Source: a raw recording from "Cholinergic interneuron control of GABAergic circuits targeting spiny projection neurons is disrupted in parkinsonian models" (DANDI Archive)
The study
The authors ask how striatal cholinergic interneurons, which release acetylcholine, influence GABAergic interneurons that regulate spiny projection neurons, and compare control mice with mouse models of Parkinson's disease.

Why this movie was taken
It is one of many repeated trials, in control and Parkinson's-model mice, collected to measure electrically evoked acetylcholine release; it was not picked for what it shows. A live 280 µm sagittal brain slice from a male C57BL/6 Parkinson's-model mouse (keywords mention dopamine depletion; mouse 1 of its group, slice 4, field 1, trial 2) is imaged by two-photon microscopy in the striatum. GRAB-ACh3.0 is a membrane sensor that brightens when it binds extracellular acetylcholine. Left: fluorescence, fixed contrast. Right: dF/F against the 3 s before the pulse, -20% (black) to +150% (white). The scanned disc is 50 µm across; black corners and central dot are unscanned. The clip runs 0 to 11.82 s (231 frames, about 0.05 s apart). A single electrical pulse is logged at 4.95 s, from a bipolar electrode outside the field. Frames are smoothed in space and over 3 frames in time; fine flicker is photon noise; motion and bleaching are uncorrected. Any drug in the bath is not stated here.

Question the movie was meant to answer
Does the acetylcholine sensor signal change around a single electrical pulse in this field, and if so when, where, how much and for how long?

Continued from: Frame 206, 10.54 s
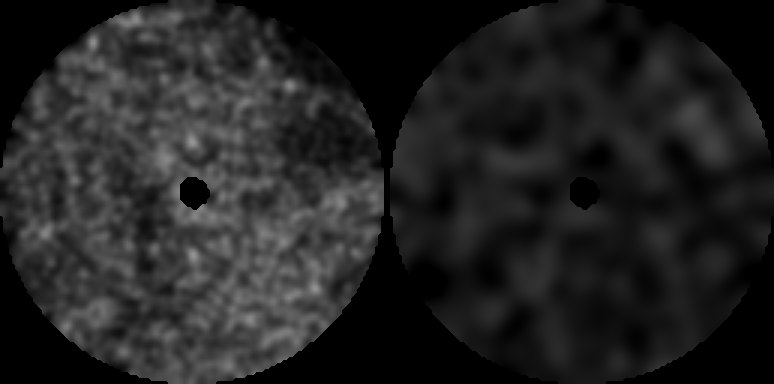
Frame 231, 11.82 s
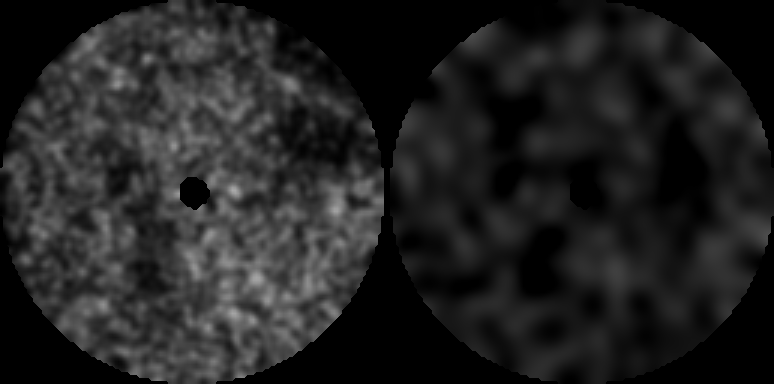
The neuropil is mostly at rest, but about 6.1 s after the pulse the sensor reports one small, brief rise that may be spontaneous acetylcholine release. From about 11.0 to 11.2 s, membranes beside the centre climb to about 25% dF/F over several micrometres, and the rest of the field rises by about 2%, three times its usual scatter. The rise is gone within about 0.3 s. It is only 3-4% of the evoked response, yet it is the largest departure outside it. A few cholinergic axons firing together near the centre could produce it; because it is so small, and the membranes nearest the centre are the noisiest, an instrumental fluctuation cannot be excluded.

A smaller spot near the sensor-poor band reaches perhaps 30% at 11.61 s and has broken up by 11.82 s, as ordinary flicker does. The sensor-poor patch swings from its raised value at 10.54 s to partly below baseline, further supporting noise on weak fluorescence. The last frame's stronger mottling may partly reflect less smoothing where the clip ends.

In this trial, the pulse evoked one large field-wide acetylcholine transient, peaking near 75% within about 0.1 s, mostly gone by 0.5 s and followed by a weak tail to about 1.5 s. Brief axonal release followed by rapid clearance explains its main phase, without showing whether dopamine loss altered either.

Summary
Striatal cholinergic axons branch densely, and the acetylcholine they release is normally cleared within a fraction of a second by diffusion and acetylcholinesterase. GRAB-ACh3.0 reports what reaches the sensor-bearing membranes. Until about 4.83 s the neuropil shows no synchronised release; tonic release could continue unseen.

Around the 4.95 s pulse, the axons release together. Sensor dF/F rises weakly at 4.88 s, through temporal smoothing, then to 40-60% over the middle at 4.93 s and about 80% at 4.98 s; the field as a whole peaks near 75% at 5.04 s. Some membranes near the rim reach 120-140%. Decline is field-wide by 5.09 s; the middle is at 25-40% by 5.19 s and 5-20% by 5.40 s. A weak shared tail then fades until about 6.4-6.5 s.

This fits one brief axonal volley followed by rapid clearance, with sensor unbinding shaping the decay. One small rise, strongest beside the centre, follows at 11.0-11.2 s. The resting signal sags smoothly by about 7% over the clip, starting before the pulse, so mild bleaching is likely. The tissue does not visibly move sideways.

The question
Yes. One pulse is followed by one large field-wide sensor transient. Onset is in the 4.93 s frame, indistinguishable from the pulse given frame time and smoothing; the peak is at 4.98-5.04 s, near 75% on average and more in rim patches, but averaging about 25% or less in the sensor-poor patch. It halves about 0.15 s after peak (early decay constant near 0.2 s), is mostly gone by 0.5 s and returns to the sagging baseline about 1.5 s after the pulse. An earlier trial in the same field gave nearly the same peak, half-fall and tail, so the response repeats. The centre-first rise appears in all six movies examined, from both groups, so it reflects scan order rather than spread from a central source. Where release occurs is only partly answered, because diffusion and noise blur sites. It cannot show an effect of dopamine loss or the recruitment route.

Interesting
1. Decay is fast, then slow: a main component with a constant near 0.16 s and a tail of roughly 10-15% of the peak lasting several hundred milliseconds. Both recur in the earlier trial. The fast phase could mean clearance still works efficiently in this dopamine-depleted tissue; in other work, 6-OHDA lesions did not change cholinesterase-mediated clearance (PMC11578179), and a compound that inhibits cholinesterase prolonged this sensor's signal in striatal slices (PMC13449880). The tail could be spread-out transmitter, late release or slow unbinding. I am confident of the time course, less of the cause. A partial cholinesterase block should lengthen the phase the enzyme governs; matched controls would show whether either phase is altered.

2. One patch just inside the rim gains about twice as much absolute signal as its surroundings, from a resting level no dimmer than theirs, and does so again in the earlier trial. It may lie near denser or stronger release sites, or hold more responsive sensor. Confidence is moderate that the difference is real, low for the cause. Imaging labelled cholinergic axons there and applying a saturating agonist would separate these. A second, dimmer patch may be inflated by its weak baseline.

3. The small rise at 11.0-11.2 s is 3-4% of the evoked response and the largest departure outside it. A few axons may have fired together; an instrumental fluctuation remains possible, and the earlier trial shows none. Long unstimulated recordings, with and without a sodium-channel blocker, would test it.

4. No abrupt field-wide undershoot or rebound follows the pulse. The cholinergic cells may not pause here, or tonic acetylcholine may be too low to reveal a pause. In other work the pause is promoted by dopamine and lost in parkinsonian mice made dyskinetic with L-DOPA (PMC12187130). Confidence is moderate for a large change, low for a small one. Recording cholinergic firing during imaging, and blocking the sensor with a muscarinic antagonist to measure its tonic signal, would separate these.

